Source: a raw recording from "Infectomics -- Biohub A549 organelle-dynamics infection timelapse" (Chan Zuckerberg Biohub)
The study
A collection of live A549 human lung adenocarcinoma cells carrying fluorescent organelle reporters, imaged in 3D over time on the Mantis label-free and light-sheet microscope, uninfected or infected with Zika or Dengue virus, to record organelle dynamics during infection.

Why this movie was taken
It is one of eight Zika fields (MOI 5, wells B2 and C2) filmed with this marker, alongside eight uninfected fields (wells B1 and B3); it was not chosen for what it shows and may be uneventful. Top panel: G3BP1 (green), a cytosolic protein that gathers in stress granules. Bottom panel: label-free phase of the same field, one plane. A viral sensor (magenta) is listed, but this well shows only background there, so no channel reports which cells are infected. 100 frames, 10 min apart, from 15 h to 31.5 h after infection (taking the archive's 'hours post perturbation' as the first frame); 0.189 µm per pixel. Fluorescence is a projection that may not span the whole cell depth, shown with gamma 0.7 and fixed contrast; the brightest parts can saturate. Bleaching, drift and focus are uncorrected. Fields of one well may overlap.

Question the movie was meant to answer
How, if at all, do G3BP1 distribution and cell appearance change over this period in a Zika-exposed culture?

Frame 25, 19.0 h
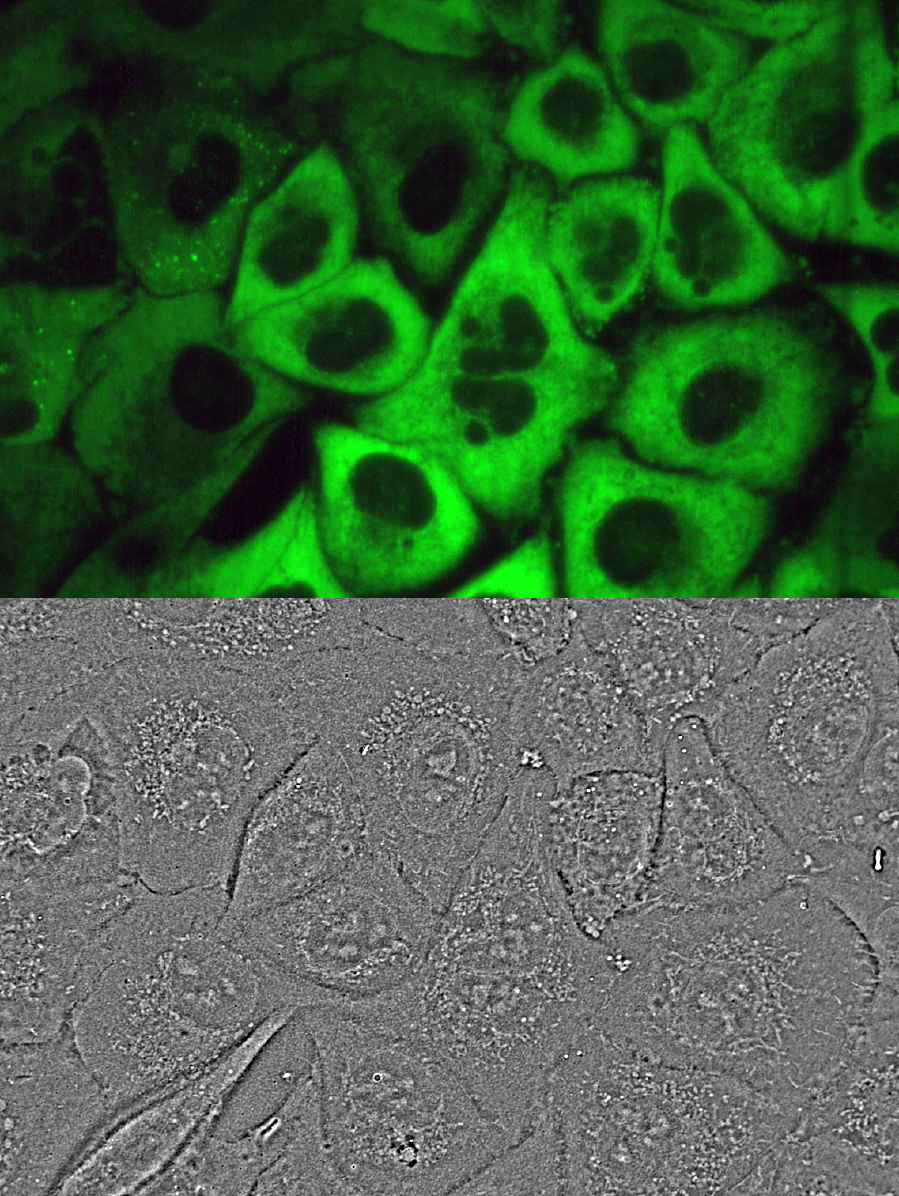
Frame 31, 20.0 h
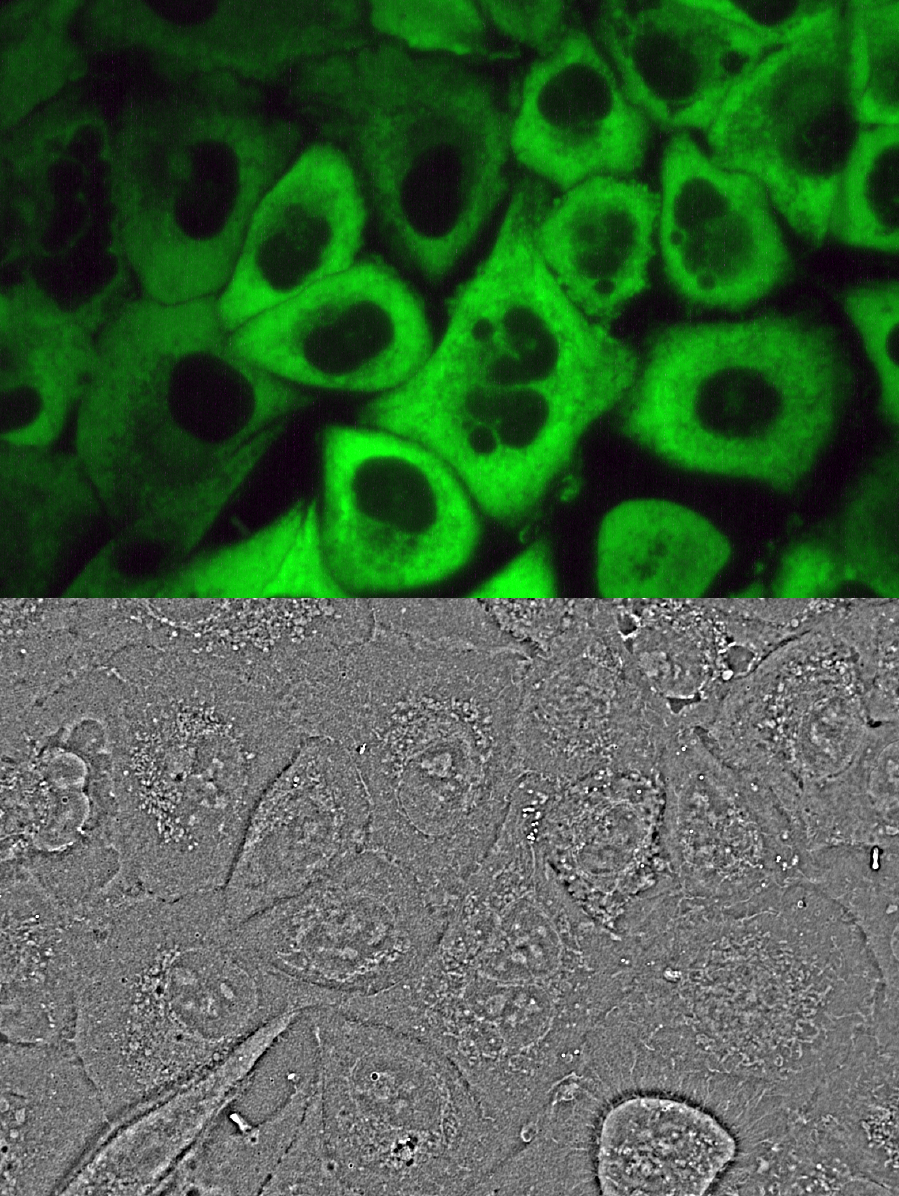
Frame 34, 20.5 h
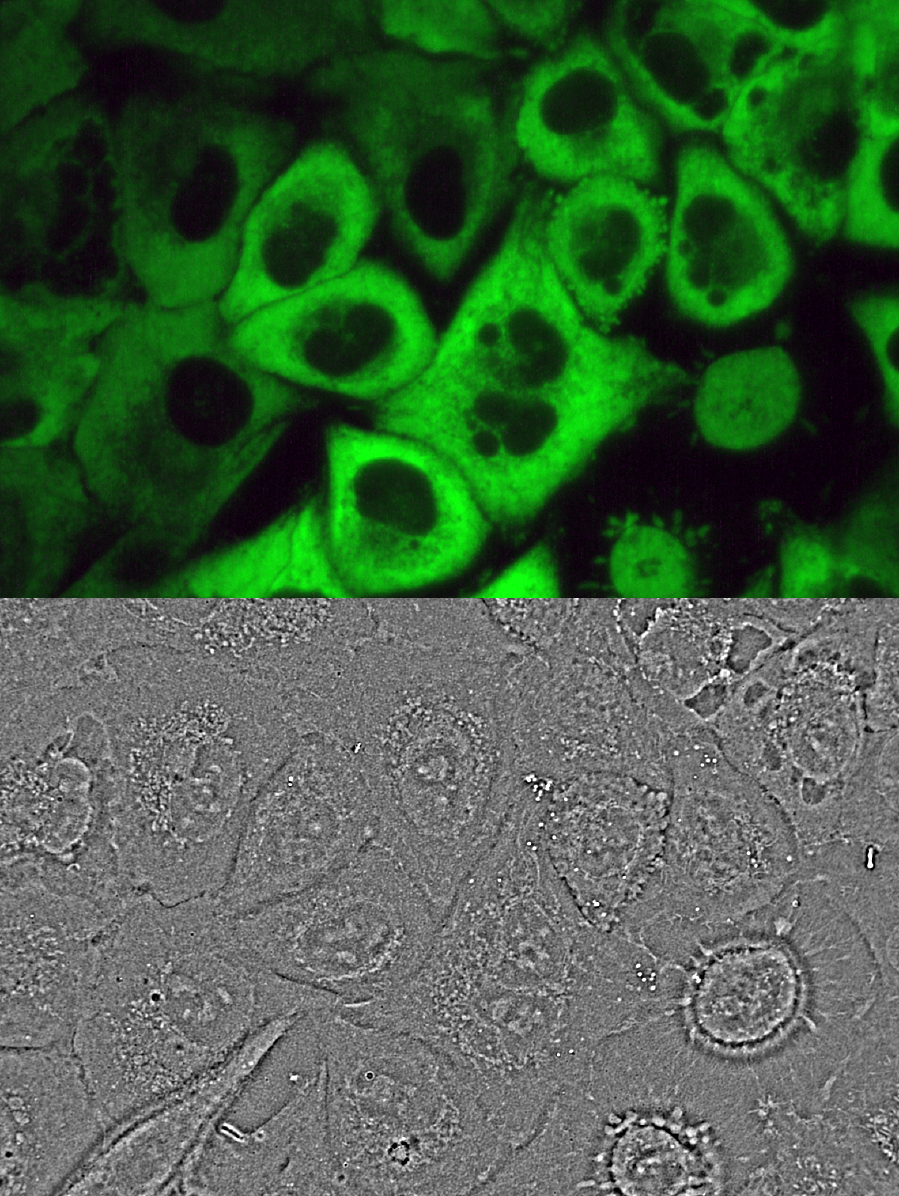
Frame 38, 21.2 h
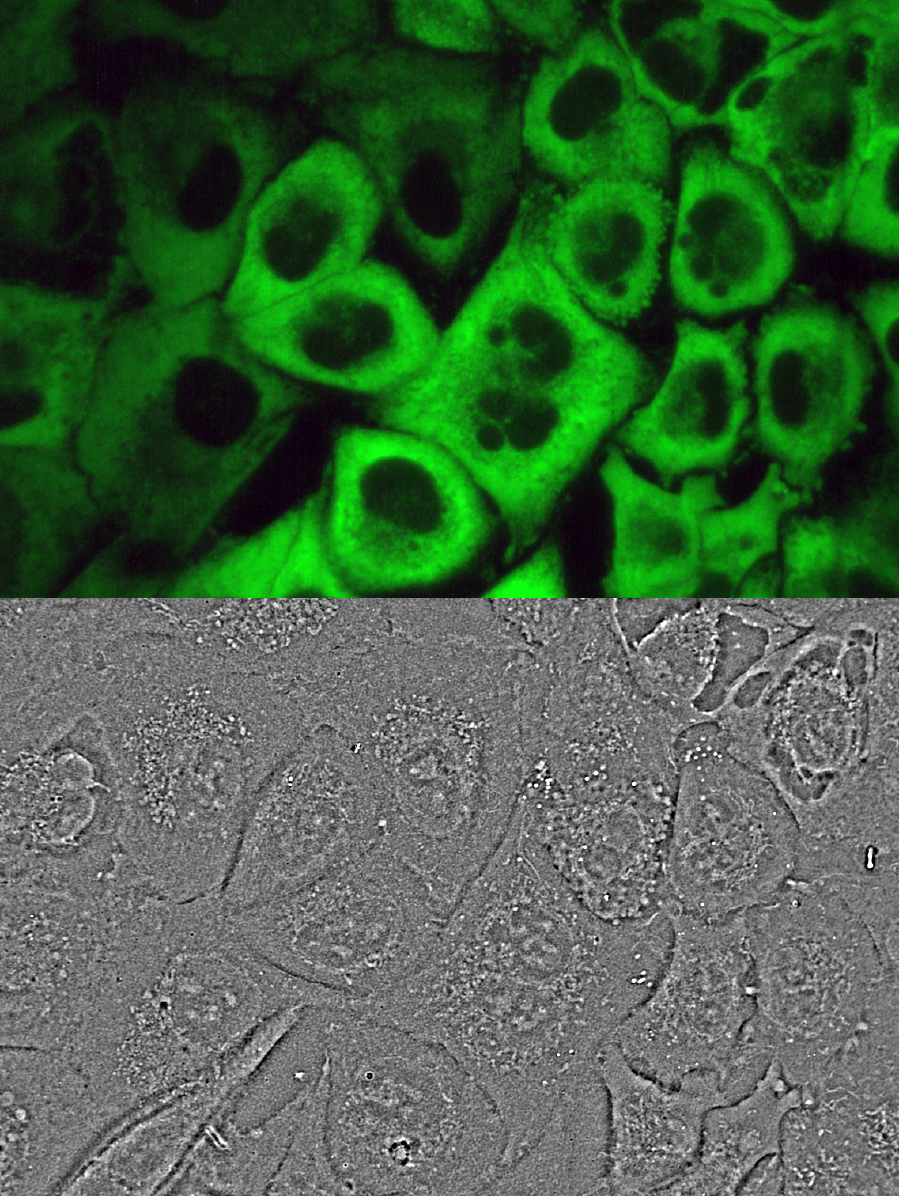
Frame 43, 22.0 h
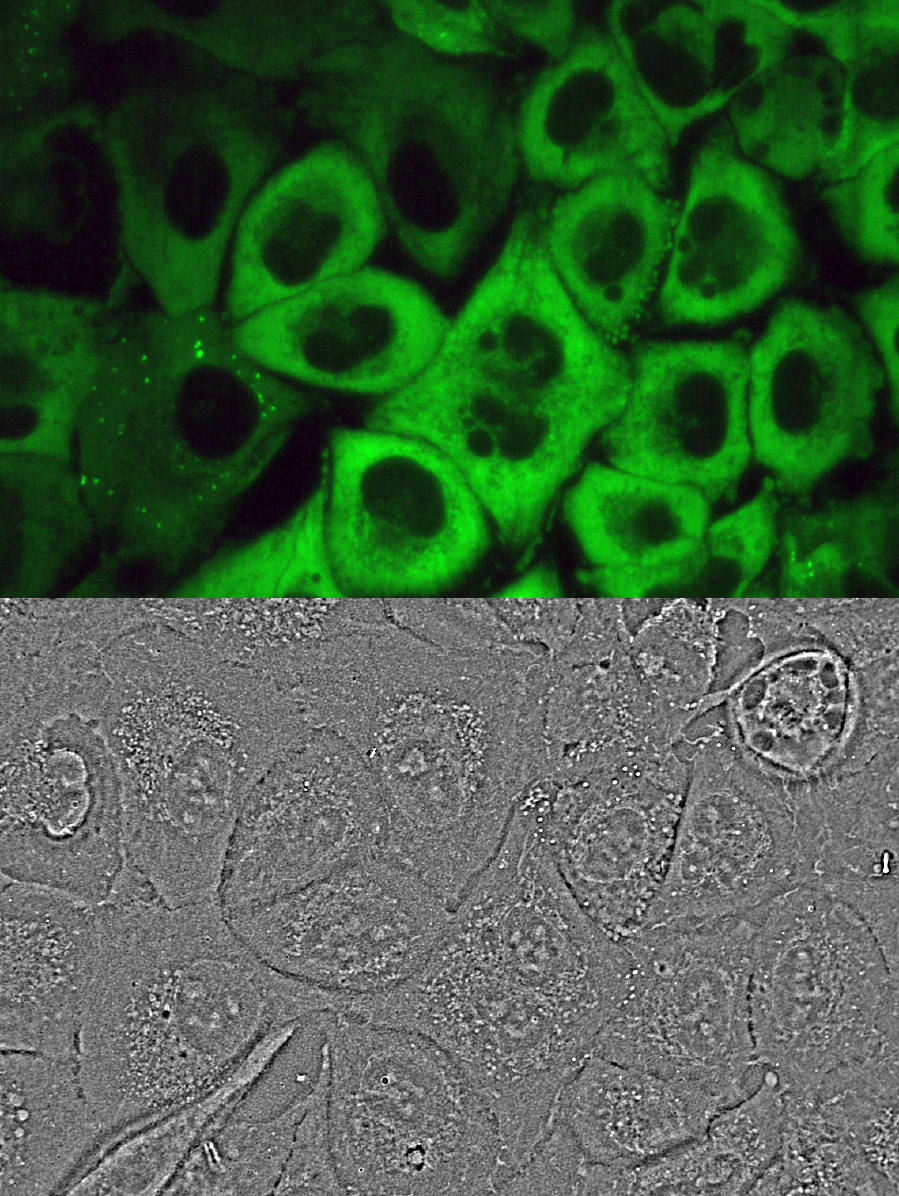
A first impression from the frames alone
A compact juxtanuclear G3BP1 body forms after or with puncta and outlasts them. Seen: in three weak expressers G3BP1 fills a patch beside the nucleus, about 7-8 µm across in one cell, in a zone that previously held little G3BP1. Puncta thin out while the patch persists, and in the upper-middle cell the patch moves with the collapsing cell. Established: ordinary stress granules are small and scattered. Inference: this may be a second G3BP1 assembly, such as an aggresome-like deposit, capture by viral replication membranes, or a condensate in the Golgi/centrosome region.

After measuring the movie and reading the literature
Stress-granule protein fills, then abruptly leaves, juxtanuclear patch
In seven Zika-exposed lung cells from two wells the stress-granule protein G3BP1 gathers into one compact patch of about 3-7 µm beside the nucleus, and in three of the seven the patch breaks up within 10-20 minutes just as small dots appear across the cell; no such patch was seen in three uninfected fields.

What could not be tested comes first. Nothing in these movies marks viral RNA, ER or centrosome, well B2 does not report infection, and no stressed uninfected cells were filmed. What the patch is remains inference.

What is seen. G3BP1 is normally thin beside the nucleus, where organelles crowd. In all three cells named by the first reader this zone becomes the brightest part of the cell: 0.67 to 4.3, 0.88 to 3.9 and 0.72 to 3.2 times the cytoplasm, 3.8-6.6 µm wide. Five more such cells were picked in two other Zika movies, one from the other well. Three uninfected movies, all of well B1, showed none at nine viewed times; 14 control zones measured 0.11-0.67, or 0.16-1.48 after snapping to the brightest nearby point, one above 1. Infected cells were hand-picked, viewing was not blinded, and an automatic detector failed to separate conditions.

The order. In the three named cells puncta come just before or with the patch, and it outlasts them. C2 cells show the opposite order, so this is no rule.

The switch. In 3 of 7 tracked cells, from two wells, the patch breaks up within 10-20 minutes as dots appear across the cell: spots rise 25 to 56, 44 to 89 and 0 to 26, while the total signal in the box hardly changes. The other four lose it gradually or irregularly, without a matching burst.

Could the data produce it? The projection may miss part of the depth, so a patch moving out of the imaged range could dim. It would not create dots at the same moment with total signal kept, and phase and sharpness elsewhere are steady, apart from a small one-frame softening in C2 at f51. Black-point subtraction exaggerates ratios in weak cells, gamma was undone, and saturation can only understate the peak. Slow growth is less protected from depth effects than the switch.

Meaning. Recruitment to the Zika replication compartment fits place and time: such compartments converge beside the nucleus at 16-28 h (PMC10754076), and fixed Huh7 cells show G3BP1 with viral dsRNA (PMC6613768). A study in RNase L-knockout A549 found no enrichment (PMC10830107). A patch that comes and goes might explain both; so might the RNase L difference. A solid aggresome fits the three abrupt losses poorly; a general condensate at the cell centre stays open.

New beyond these papers: the live single-cell course and the abrupt switch. Live ER plus G3BP1 imaging, with arsenite-treated uninfected cells and dsRNA staining, would decide.

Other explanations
(a) Aggresome-like or pericentriolar deposit, about 15%. For: single, juxtanuclear, vesicles around it. Against: in 3 of 7 cells it disperses within 10-20 min, which a solid deposit should not do; 4 of 7 fade slowly or irregularly, which it could. (b) Condensate at the Golgi/centrosome in a general, not virus-specific, stress response, about 20%. For: same place, exchange with puncta. Against: nothing direct; controls were unstressed. In 14 better-placed control juxtanuclear zones the ratio was 0.11-0.67 as placed and 0.16-1.48 after the same snapping to the brightest nearby point; the one above 1 is cytoplasm between nuclear lobes. (c) Thickness or projection, about 5%: see full report. (d) Dying cells, about 5%. For: upper-middle and B2_000001 top collapse later and left vacuolates. Against: C2 left, C2 upper-left, B2_000001 left and upper-left stay attached for hours.

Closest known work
Nearest: PMC6613768 (passages opened). Same: Zika, MOI 5, 24 h, G3BP1 strongly colocalised with dsRNA, about 10% of cells with granules. Differs: fixed Huh7, no time order, no reversal. PMC10830107 (opened): A549 RNase L-knockout, 24 h, fixed; G3BP1 not enriched in replication organelles, the opposite result. PMC10754076 (opened): live ER imaging of perinuclear compartments in HeLa; retrieved passages do not mention G3BP1. PMC11962251 (review, opened): flaviviruses recruit G3BP1 from disassembled granules to replication sites, citing PMC6613768. PMC4054376 (TIA-1 at perinuclear TBEV sites): not available, title only. PMC7008361 (RNase L-dependent bodies): abstract only. Left as new: the single-cell time course and the abrupt, mass-conserving patch-to-puncta switch.

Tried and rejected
Automatic patch detection did not separate conditions (247-298 tracks per movie in both) and is not used for counts; its top 20 candidates per control movie contained no compact juxtanuclear patch by eye. First spot counter was noise-dominated. First control points partly fell on nuclei or edges and were replaced by 14 others, of which one (point 11, 0.11) still lies on a nucleus. Presence/absence rests on unblinded viewing of nine times per movie: short patches in controls may be missed. Patch cells were hand-picked and the denominator of all cells was not counted. Claim 'reverse switch back into the patch' was dropped: puncta thin as the patch fills in the left and upper-left cells, but not in C2 left. 'Only weak expressers' was dropped: brighter B2_000001 cells have patches.

